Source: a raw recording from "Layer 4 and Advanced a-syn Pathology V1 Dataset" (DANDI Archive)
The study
Alpha-synuclein preformed fibrils, which seed Lewy-like aggregates, were injected into mouse primary visual cortex (V1), and neuronal calcium was later imaged there in vivo, in layer 4 (3-6 months) and at an advanced stage of pathology (11-13 months).

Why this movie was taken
It is one of many runs in the advanced-stage set. Live Thy1-jRGECO1a mouse 1223, 11 months after injection; the file does not say whether it got fibrils or was a control. Two-photon imaging of jRGECO1a, a red calcium indicator in excitatory neurons that brightens when they fire; aggregates are not labelled. Left: fluorescence, fixed contrast. Right: dF/F of the same field against each pixel's 30th percentile, 0% (black) to +66% (white); fine speckle is noise, embossed edges are tissue motion. Labelled DG, read as drifting gratings; stimulus times not stored. 150 frames, 0.4 s apart, 0-59.6 s, an excerpt (raw frames 763-1362 of 1500 at 10 Hz), 4 averaged per frame, rigidly aligned (largest shift 4 px), smoothed in time and space, so brief events are blurred. Scale and depth not given; picture may be rotated or mirrored. It was not chosen for its content and may be uneventful.

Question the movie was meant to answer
Which parts of the field, if any, change in calcium signal during a visual stimulation run, when, and are the changes isolated or shared?

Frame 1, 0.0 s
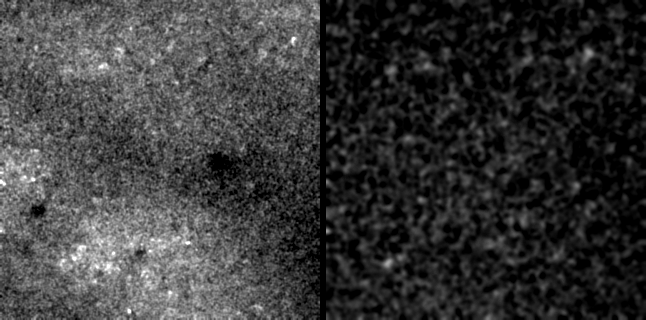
The tissue is a patch of living mouse V1, where excitatory neurons carry jRGECO1a in their cell bodies and processes. When a neuron fires, calcium enters through voltage-gated channels and the indicator brightens, then fades over hundreds of milliseconds as calcium is cleared. In healthy V1, a drifting grating drives cells tuned to its orientation and direction, so responses are usually selective and scattered, while running or arousal can raise activity more widely. Fibril-seeded alpha-synuclein aggregates could disturb this signalling, but this animal's treatment is unknown, so the run can show only how this patch behaves.

At the start, the network looks mostly quiet. Fine, diffuse neuropil fills the field, and few cell bodies stand out. The compact dark gaps are probably blood vessels in cross-section, and the broad dim band may be shadowed by a vessel above. Clustered bright puncta could be active processes, but jRGECO1a is known to build up in lysosomes and aged neurons hold autofluorescent lipofuscin, so brightness alone does not mean firing. The dF/F is mostly noise, with one small spot standing out within the lower punctate cluster, perhaps a small active process or cell; whether it persists or decays will help decide.

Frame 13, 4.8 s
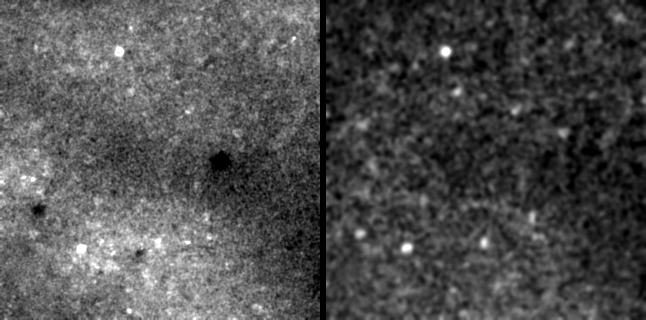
The patch moves from isolated firing to a brief, shared rise in activity. Early on, activity is confined mostly to the lower punctate cluster. One compact element flares at 0.8 s and is dim by 1.6 s, and an immediate neighbour brightens at 2.4 s, peaks near 3.2 s, falls to about half of that by 4.0-4.4 s and strengthens again at 4.8 s. That course fits renewed bursts of spikes, with calcium partly cleared between them. These are adjacent elements, and the weak spot at 0.0 s lay beside them, so it did not simply persist.

At 4.8 s, a round, probably somatic cell in the upper tissue lights up strongly, along with several weaker ones, while the neuropil rises diffusely to about 14% dF/F. Distant cells and neuropil rising together suggest a common input, perhaps a grating onset or arousal. The fixed bright puncta keep their brightness and places, so tissue movement explains little of it. Puncta at the tissue's left edge stay bright with little dF/F, favouring stored indicator or lipofuscin there.

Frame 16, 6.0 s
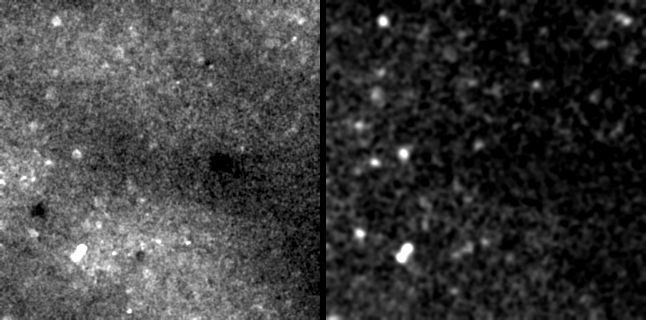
The shared rise subsides by about half within a second, and the active set moves to other cells. The diffuse neuropil signal is still at its height at 5.2 s, near 14% dF/F, then falls to about 7% by 6.0 s, least on the side of the punctate cluster, so some common drive seems to continue. The bright upper cell is nearly gone by 5.6 s, as expected once firing stops and calcium is cleared. In the lower cluster, one element stays bright from 4.8 s and its neighbour joins strongly by 6.0 s, so these elements, which flared separately before, may now share drive or be parts of one cell.

Several small round, soma-like spots brighten at 5.2-6.0 s on the same side of the tissue. That could be cells with different tuning, but the pattern of fixed bright puncta begins to drift from its usual arrangement by 6.0 s, so a slight displacement may have exchanged some cells. The large vessel is a poor guide to depth, because its dark lumen sits at the display floor and its outline changes with the brightness around it.

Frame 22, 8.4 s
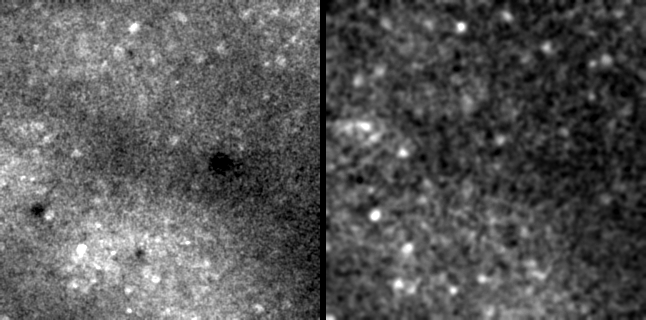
Activity first winds down cell by cell over a diffuse signal that never fully clears, then a second broad rise begins. In the lower cluster, one element of the bright pair is nearly gone by 6.8 s, while its neighbour stays strong to 7.2 s and then loses about a third of its signal by 8.0 s. Their separate decays weaken the idea that they are parts of one cell. The neuropil rises slightly near 6.8 s as several scattered cells brighten, and one low in the tissue peaks near 7.6 s and is lost by 8.4 s, so recruitment is mostly staggered.

At 8.0-8.4 s, the neuropil rises strongly, and a soma-like spot beside the small left vessel and an upper cell light up. This resembles the rise near 4.8 s and could again reflect shared visual or arousal drive. But one small vascular gap disappears while another appears, and the fixed puncta lose contrast at the same time. Depth motion, perhaps from running, probably exchanged some cells, so only part of this rise can be credited to calcium.

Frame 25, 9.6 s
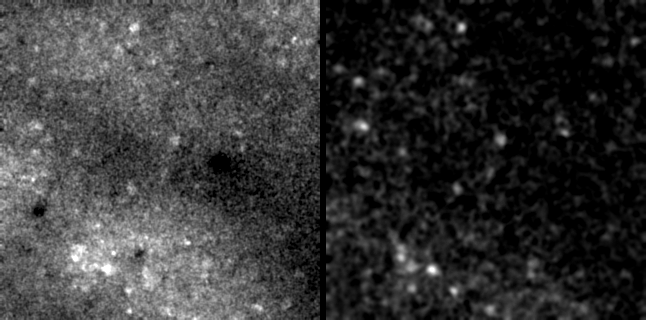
The second shared rise peaks at 8.8 s as the strongest so far, near 18% dF/F, and single cells outlast it. The neuropil then falls through 9.2 s to a low level by 9.6 s, as expected if common drive stops and calcium is cleared. It peaks 3.6-4 s after the first rise. In another grating run of this same mouse, shared rises recur every 4 s, so the spacing fits a grating cycle, although two events cannot show a rhythm here.

Cells do not follow one time course. The soma-like spot beside the small left vessel stays strong at 8.8 s and is lost by 9.6 s, while a cell near the large vessel peaks at 8.8-9.2 s. In the lower cluster, signal spreads among neighbours and a separate element lights up at 9.2 s, staying bright as the neuropil falls. This suggests local firing on top of shared drive.

The peak also coincides with a clear displacement: the brightest fixed puncta lose nearly a fifth of their contrast at 8.4-9.2 s. Movement, perhaps running, probably exchanged some cells and may have shaped the rise.

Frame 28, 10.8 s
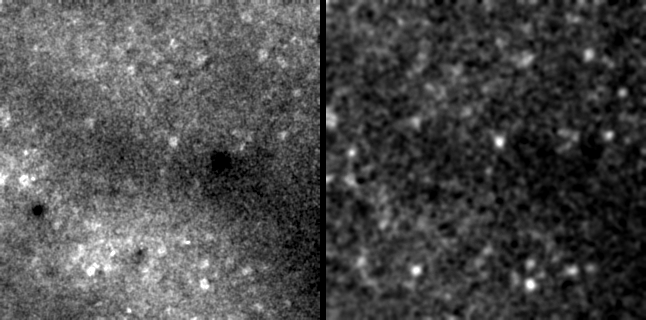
The network falls to a low level, then starts a third shared rise. By 10.0 s neuropil and most cells are near baseline, and the bright lower-cluster element is fading, as expected when firing stops and calcium is cleared. The neuropil then lifts across the tissue at 10.4 s and further at 10.8 s, to about 12% dF/F, as separate cells brighten, most strongly the cell beside the large vessel and one low in the tissue. This again suggests shared visual or arousal drive. It comes only 2 s after the second peak, so it does not fit a 4 s grating cycle by itself; it may be an added, movement- or arousal-linked event, which leaves such a cycle possible.

The active set changes too: a neighbouring element lights up in the lower cluster, and new spots appear at the left edge, some beside dark dF/F pits. The fixed puncta still depart from their usual pattern, so displacement, perhaps from running, probably contributes again. The cell beside the large vessel is firmer evidence of renewed firing, because it dims at 10.0 s and brightens again in place.

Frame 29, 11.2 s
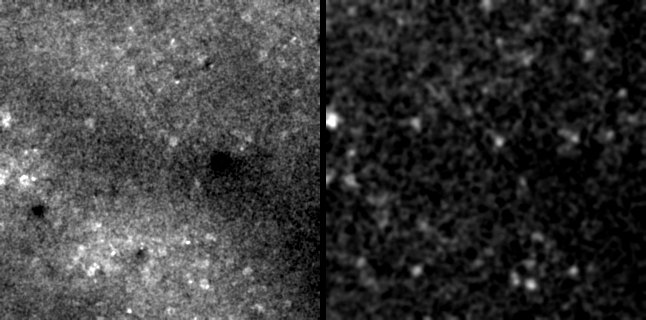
The third shared rise is ending. The neuropil falls to about half its peak by 11.2 s, from 12% to under 7% dF/F, so the rise is brief, like the earlier ones. The cells lit at 10.8 s, including the one beside the large vessel, the lower-cluster element and the one low in the tissue, dim in the same places but mostly keep more of their signal than the neuropil. That fits firing that is slowing or has just stopped; each displayed frame blends about a second of recording, so a small lag of somata behind neuropil is not firm.

Part of the drop may be mechanical. A small vascular gap in the upper tissue sharpens and the dark dF/F pit at the left fades as the neuropil falls, suggesting the brain is moving back toward its usual plane. Movement has now accompanied the second and third rises most clearly, so running or arousal becomes a likely companion, though gratings are not excluded.

One structure at the left edge brightens strongly against this decline. It could be firing independently, but with puncta nearby and the tissue shifting, a bright deposit moving into focus is also possible.

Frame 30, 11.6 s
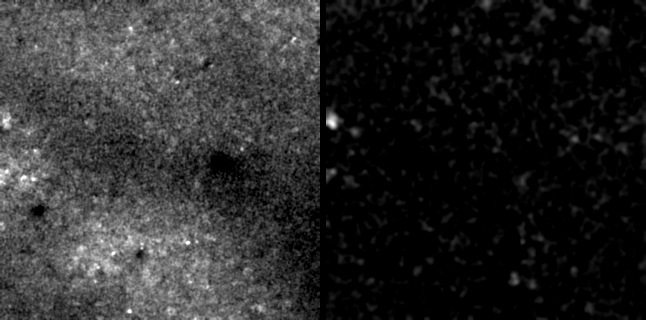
The third rise finishes clearing, and the patch drops to its lowest level so far. The cell beside the large vessel and the one low in the tissue lose nearly all their signal, and the lower-cluster element keeps only a trace. Their loss, together with the last of the neuropil signal, fits firing having stopped and somatic calcium then being removed. Many compact bright puncta stay in place while these rounder, soma-like spots fade, which supports true calcium loss in at least some cells.

The diffuse signal falls below its baseline almost everywhere at once. Because that baseline is itself set within this active clip, shared quiet is enough to produce it. The fixed puncta have returned to their usual pattern and are not dimmer, so the tissue has probably settled back into its plane, and a general loss of light is not the cause.

The left-edge structure stays at full strength while everything else goes quiet, with a weak spot beside it. Sustained firing is possible, and so is a stored deposit brought into focus.

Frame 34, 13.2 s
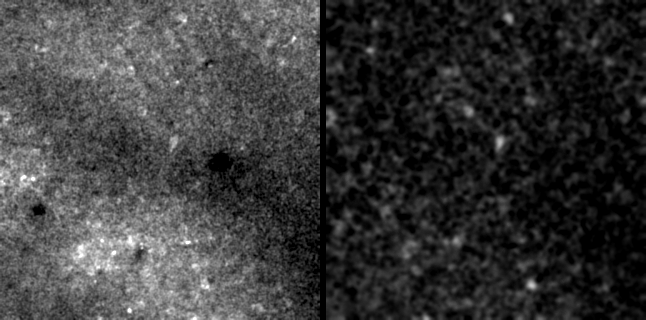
The patch comes out of its low in a fourth, modest shared rise, and two cells that fired together in the previous rise fire together again. The diffuse signal stays suppressed at 12.0 s, then climbs over 12.4-12.8 s to about 6% dF/F at 13.2 s. The fixed puncta keep their pattern and contrast throughout, so this recovery is probably calcium rather than refocusing. It peaks about 4.4 s after the second rise, near the 4 s spacing expected if gratings contribute.

The cell beside the large vessel emerges at 12.8 s and brightens at 13.2 s. It lies where that cell fired at 8.8-9.2 and 10.8 s, and its outline now tapers, perhaps because part of a dendrite is included. The round cell low in the tissue brightens strongly at the same moment, as it did at 10.8 s. Repeated co-activation at fixed positions favours shared drive to a preferred subset, such as a common grating preference or arousal input.

The left-edge structure dims by 12.0 s, which weakens my stored-deposit reading; calcium clearance or movement out of focus could explain that.

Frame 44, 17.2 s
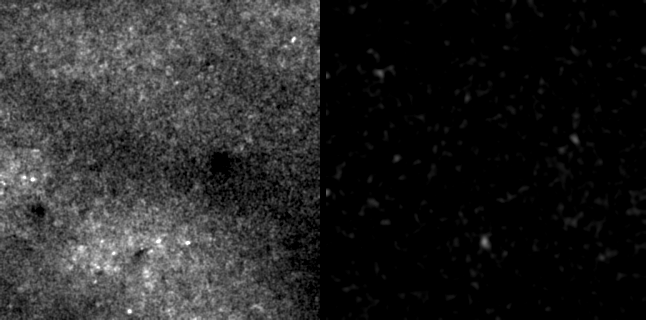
Firing passes between cells, another modest shared rise follows, and the patch then falls sharply to a new low. The tapered cell has dimmed by 14.0 s, and the low round cell is lost. The left-edge structure flares again at 14.0 s, then fades, so a purely static deposit looks less likely. By 14.8-15.2 s a different round cell low in the tissue fires, and it has faded by 16.0 s. Meanwhile a punctum-bearing cell near the small left vessel builds to a strong peak at 15.6-16.0 s with the landmarks steady, the firmest single-cell response here; bright puncta can evidently sit in or beside active cells.

The diffuse rise at 16.0-16.4 s reaches about 8% dF/F and brings back the tapered cell weakly and an upper cell last lit at 13.2 s, both in place, suggesting repeated drive. By 17.2 s the diffuse fluorescence has dropped by about an eighth, while the fixed puncta keep their brightness and pattern. That argues against dimming or loss of focus and favours a genuine, shared fall in calcium. One lower-cluster spot remains, at a place that also fired during the first rise.

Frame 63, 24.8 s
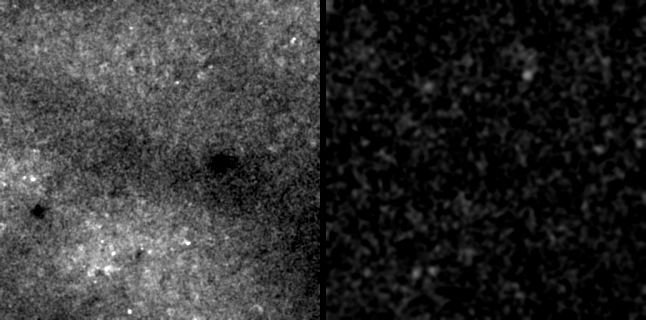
The patch drops to its quietest point yet, then recovers into sparse firing that passes between cells. The diffuse fluorescence bottoms out near 18.0 s, almost a fifth below its 16.4 s level, and nearly all dF/F is gone through 18.4 s. The fixed bright puncta are neither dimmer nor displaced, so this is probably real, widespread quiet in neuropil and cells. The large vessel looks broader only because its darkened surroundings reach the display floor.

A cell at the edge of the upper tissue fires near 19.6 s as the neuropil returns. The diffuse signal is modestly raised at 20.8 s, when three widely separated round cells are strongly active, two in the upper tissue and the punctum-bearing cell near the small left vessel that peaked at 16.0 s. Their signals are lost by 22.4 s, which fits brief spiking followed by calcium clearance.

A spot in the dim band between the two main vessels is active at 19.6 s and through 22.0-24.0 s in the same place, not clearly at 20.8 s, and is lost by 24.8 s, favouring one cell driven repeatedly. By 24.8 s, weaker activity has moved to an upper cell beside a small gap and a lower-cluster pair. Selective visual or spontaneous drive could explain this turnover.

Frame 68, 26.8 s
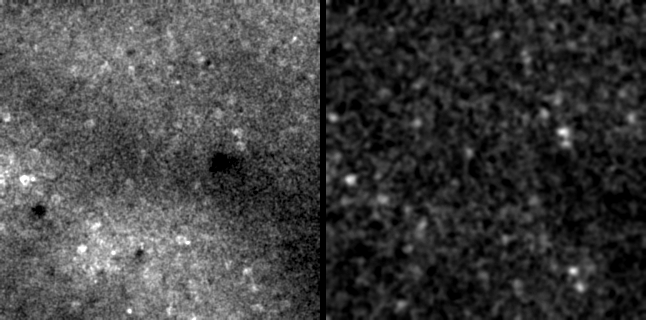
The patch falls quiet again, then builds stepwise into another shared rise. By 25.2 s the lower-cluster pair has nearly gone and the upper cell is only weak. The first cell to recover lies just above the dim band: it appears at 25.6 s, peaks at 26.0 s and is fading by 26.8 s while the neuropil climbs, so its firing probably follows its own drive. Two adjacent spots near the large vessel instead build from 26.0 to 26.8 s, joined by a pair low in the tissue from 26.4 s. By 26.8 s the punctum-bearing cell near the small left vessel, which fired at 16.0 and 20.8 s, is strong again, and the separate left-edge structure is moderately active. These neurons seem to be recruited in sequence before the diffuse signal rises, through selective visual input or arousal.

The fixed puncta hold their pattern at 25.6-26.0 s, when this recruitment starts, so the first cells are unlikely to have been brought in by movement. The match begins to loosen only by 26.8 s, as the neuropil climbs.

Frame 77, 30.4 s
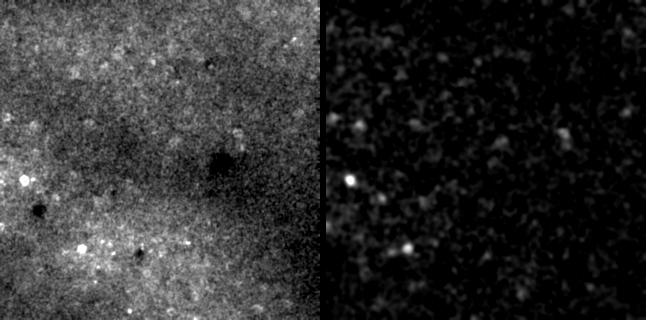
This shared rise is the longest so far, staying near 10-11% dF/F through 29.6 s, and single cells come and go within it. Beside the small left vessel, a cell lights up strongly at 27.2 s as a bright ring, fitting cytosolic indicator around a dimmer nucleus and so a true soma. It drops to less than half by 28.8 s and is strong again at 29.6-30.0 s, so it probably fired two bursts. In the lower cluster, two neighbours are active together from 27.2 s; the upper one is strongest at 27.6-28.8 s and nearly gone by 29.6 s, while the lower one climbs to a peak near 30.0 s. Their different courses over this overlap fit separate neurons with partly shared drive, though whether gratings set the order cannot be told.

The brightest fixed puncta lose contrast during 27.2-29.6 s and recover by 30.4 s as the diffuse signal collapses, so displacement accompanies this rise and its return probably exaggerates the fall. The punctum-bearing cell near the small left vessel stays bright through the rise and this collapse, suggesting sustained firing.

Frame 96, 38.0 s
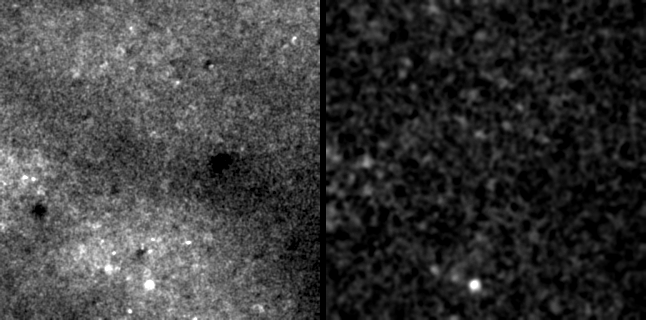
The long rise clears, sparse firing passes between cells, and a modest shared rise follows at 35.2 s. The punctum-bearing cell near the small left vessel and the lower-cluster neuron that outlasted the collapse fade over 30.8-32.8 s. Indicator decay in Thy1-jRGECO1a mice has a half-time below 0.2 s (PMC6181368), so this slow loss suggests firing tapering off rather than slow calcium clearance. The left-edge structure that brightened at 11.2 and 14.0 s flares again at 31.2 s and fades, which makes an active cell likelier than a static deposit.

Separate upper cells light up at 32.8 and 34.4 s. At 35.2 s the neuropil reaches about 7% dF/F, with landmarks largely steady, around which time the punctum-bearing cell, the cell above the dim band and the round cell low in the tissue become active; the first two have faded by 36.8-37.2 s. The low cell then returns and fires strongly from 37.6 s through 38.0 s over a similar diffuse level. Most of these cells have fired before in the same places, so recurring visual or spontaneous drive is likelier than tissue exchange.

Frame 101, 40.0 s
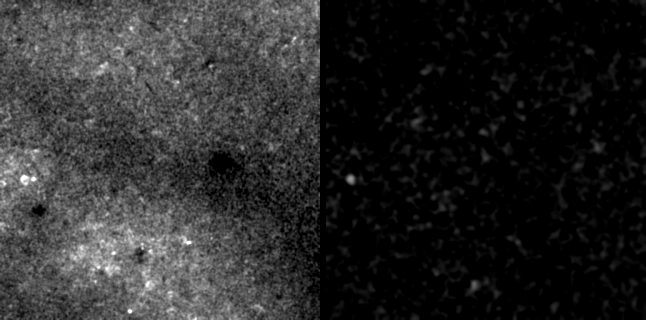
The patch produces its clearest synchronous event so far: several widely spaced neurons become strongly active together on top of a shared neuropil rise, then most lose their calcium signal within about a second. The low round cell leads, active since 37.2 s, with a lower-cluster neighbour faint at 38.0 s. At 38.8 s that neighbour, a ring-like cell at the edge of the lower cluster, the punctum-bearing cell near the small left vessel and a cell beyond the large vessel are all at or above 50% dF/F, while the neuropil reaches about 10%. This pattern suggests a co-recruited subset within a broader drive, perhaps sharing grating preference or an arousal input. The cell above the dim band joins later, strongest around 39.2 s.

Neuropil falls at 39.6 s and somatic signals decline in place, as expected when firing stops. By 40.0 s the left-vessel cell is the main survivor; its ring-like outline supports a soma, which probably fired longer.

The fixed puncta keep their brightness and the active cells stay in place through recruitment and collapse, favouring real calcium entry followed by real quiet over refocusing.

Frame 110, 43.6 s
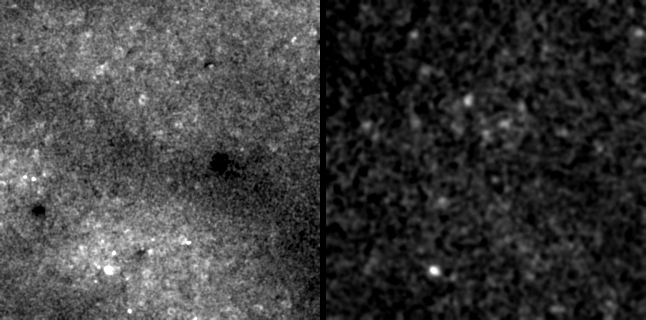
The patch passes from near silence broken by single cells into another shared rise. By 40.8 s the left-vessel cell has cleared, and one compact cell beside the ring-like cluster-edge cell of the 38.8 s event, but separate from it, begins to fire; it peaks at 41.2 s, weakens by 41.6 s and is gone by 42.4 s. The surrounding neuropil stays low throughout, so this is probably a brief burst followed by calcium clearance, independent of shared drive. A cell at the upper border of the tissue peaks slightly later, at 41.6 s.

After the 42.4 s low, neuropil and scattered cells have risen by 43.2 s and strengthen at 43.6 s. The strongest responder is a lower-cluster neuron that took part in the 38.8 s event, while a ring-like cell above the dim band stays bright, favouring a soma. Shared visual or arousal input could recruit both, with local differences setting response size. The fixed puncta keep their pattern and brightness, so the diffuse rise is probably mostly calcium.

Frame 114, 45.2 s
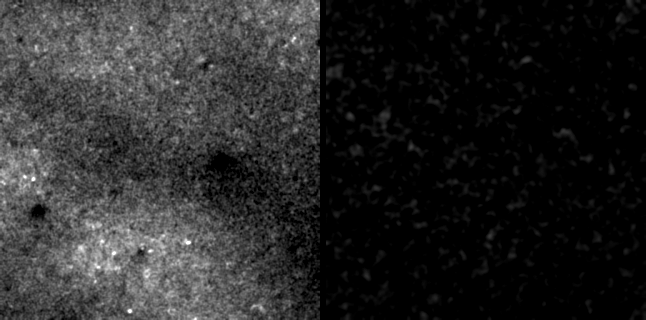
This shared rise ends in two stages: the strongest cells quieten first, then the diffuse signal collapses. The ring-like cell above the dim band has largely cleared by 44.0 s. The lower-cluster neuron weakens then and is gone by 44.4 s, its round glow shrinking to small puncta while nearby puncta stay bright. That fits a burst ending and calcium being cleared from a cell that contains or overlies stored indicator or lipofuscin.

The neuropil stays near its peak, about 7% dF/F, through 44.4 s, falls at 44.8 s and nearly vanishes across the tissue by 45.2 s. It therefore outlasts the brightest somata by roughly half a second, which fits neuropil carrying input and activity from processes of cells outside this plane. Weaker spots beyond the large vessel at 44.4-44.8 s may be late, isolated firing.

The fixed puncta stay in place and keep their brightness as the diffuse signal falls, so the final drop is probably genuine shared quiet rather than dimming or a depth shift.

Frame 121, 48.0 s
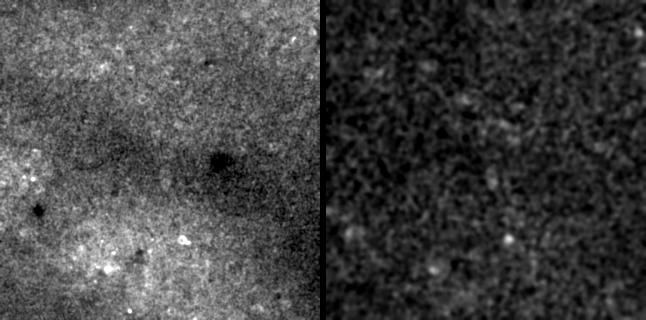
The patch stays nearly silent until about 46.0 s, then a few neurons fire together before the neuropil catches up. The ring-like cell at the edge of the lower cluster leads, faint at 46.4 s and very bright at 47.2-47.6 s. It forms a small ring beside bright puncta that were already there, so it is a soma, and it is the one that joined the 38.8 s event, not its neighbour that fired alone at 41.2 s. By 47.2 s it is joined by the cell beyond the large vessel, also a member of that event, and by cells below the small left vessel and at the upper tissue edge. Two members returning together support a recurring co-active subset.

The cell beyond the vessel fades first; by 48.0 s the other companions are weaker too, while the leading cell is dimmer but still strong.

The neuropil is still climbing at 48.0 s, as another lower-cluster cell brightens. Local or longer-range inputs could still be active after these somata start to quieten. The fixed puncta keep their pattern and brightness, so the diffuse rise is probably calcium rather than refocusing.

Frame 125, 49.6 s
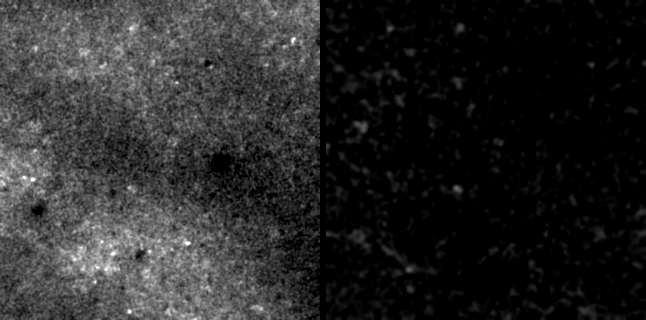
This shared rise peaks at 48.4 s near 14% dF/F, passes to a different set of cells and then collapses. The peak comes about 4.4 s after the previous one. By 48.4 s the leading cell's dF/F is nearly gone and its ring is shrinking to the steady puncta, as expected once firing stops and calcium is cleared. The neuropil stays high through 48.8 s, and a second lower-cluster cell stays active until then, fading at 49.2 s.

At 48.8 s, cells in the upper tissue, near the large vessel and in the dim band brighten together; the one near the vessel is the cell that fired repeatedly at 9-13 s. Shared drive could recruit them. A small gap sharpens beside the dim-band cell at the same moment, so a slight local shift may contribute there.

By 49.6 s nearly all dF/F is lost, most completely on the large-vessel side. Fixed puncta keep their brightness on both sides of the tissue, so this is probably real quiet rather than uneven dimming. The dim-band cell persists weakly, as does a thin, process-like line in the lower cluster, perhaps a dendrite or a motion edge.

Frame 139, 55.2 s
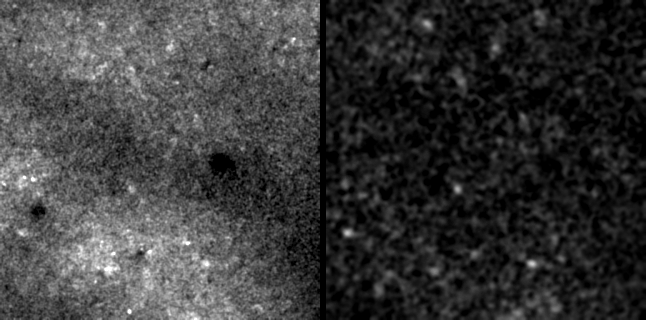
The patch recovers unevenly, then alternates brief diffuse rises with selective firing. At 50.4 s, the neuropil lifts slightly, and only on the left-edge side, along with separate upper and dim-band cells, while the large-vessel side stays dark. Fixed puncta are equally bright on both sides, so local activity is likelier than tilt or uneven dimming. By 51.6 s those cells are quiet, and an upper neuron and another at the lower tissue border are active.

A modest shared rise at 52.4 s, 4 s after the last large one and near 6% dF/F, has largely cleared by 53.2 s. The same upper neuron, not distinct during that rise, returns weakly at 53.2 s, is strong at 54.0-54.4 s and fades by 55.2 s. The dim-band cell seen at 49.6 s follows a similar course, its brightest signal coming while the surrounding neuropil is nearly silent. Both probably fired renewed bursts, with shared selective input or coincidence explaining the match.

By 55.2 s the neuropil rises again, and cells low in the tissue and below the small left vessel light up in places where they fired before.

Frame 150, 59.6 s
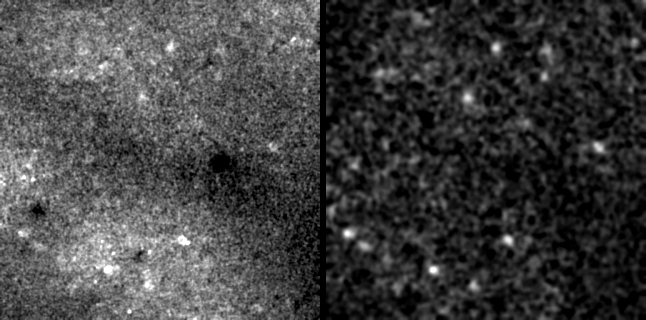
The patch completes another shared rise, falls nearly silent, then re-engages the subset that fired together at 38.8 s. Neuropil peaks near 56.0 s, about 10% dF/F, with a ring-like upper soma, and falls across the tissue to about 2% by 57.2-57.6 s. Fixed puncta hold their brightness, so this is probably reduced firing.

Activity returns cell by cell. From 58.4 s a lower-cluster neuron and the low round cell build together, peaking at 58.8-59.2 s, and by 59.6 s the ring-like cell at the cluster edge and the cell beyond the large vessel are strong too. These four were all prominent at 38.8 s; only the punctum-bearing cell near the small left vessel is missing. The cell below that vessel also returns, strong at 59.6 s. The last frame is noisier, so its weakest spots are doubtful, but these are strong and in place.

Across the run, this patch shows isolated firing, a recurring co-active subset and shared rises. The last few, at 44.0, 48.4, 52.4 and 56.0 s, are about 4 s apart, the spacing seen in other grating runs. Gratings therefore probably contribute, but without stimulus or running records their share cannot be separated from arousal and spontaneous drive.

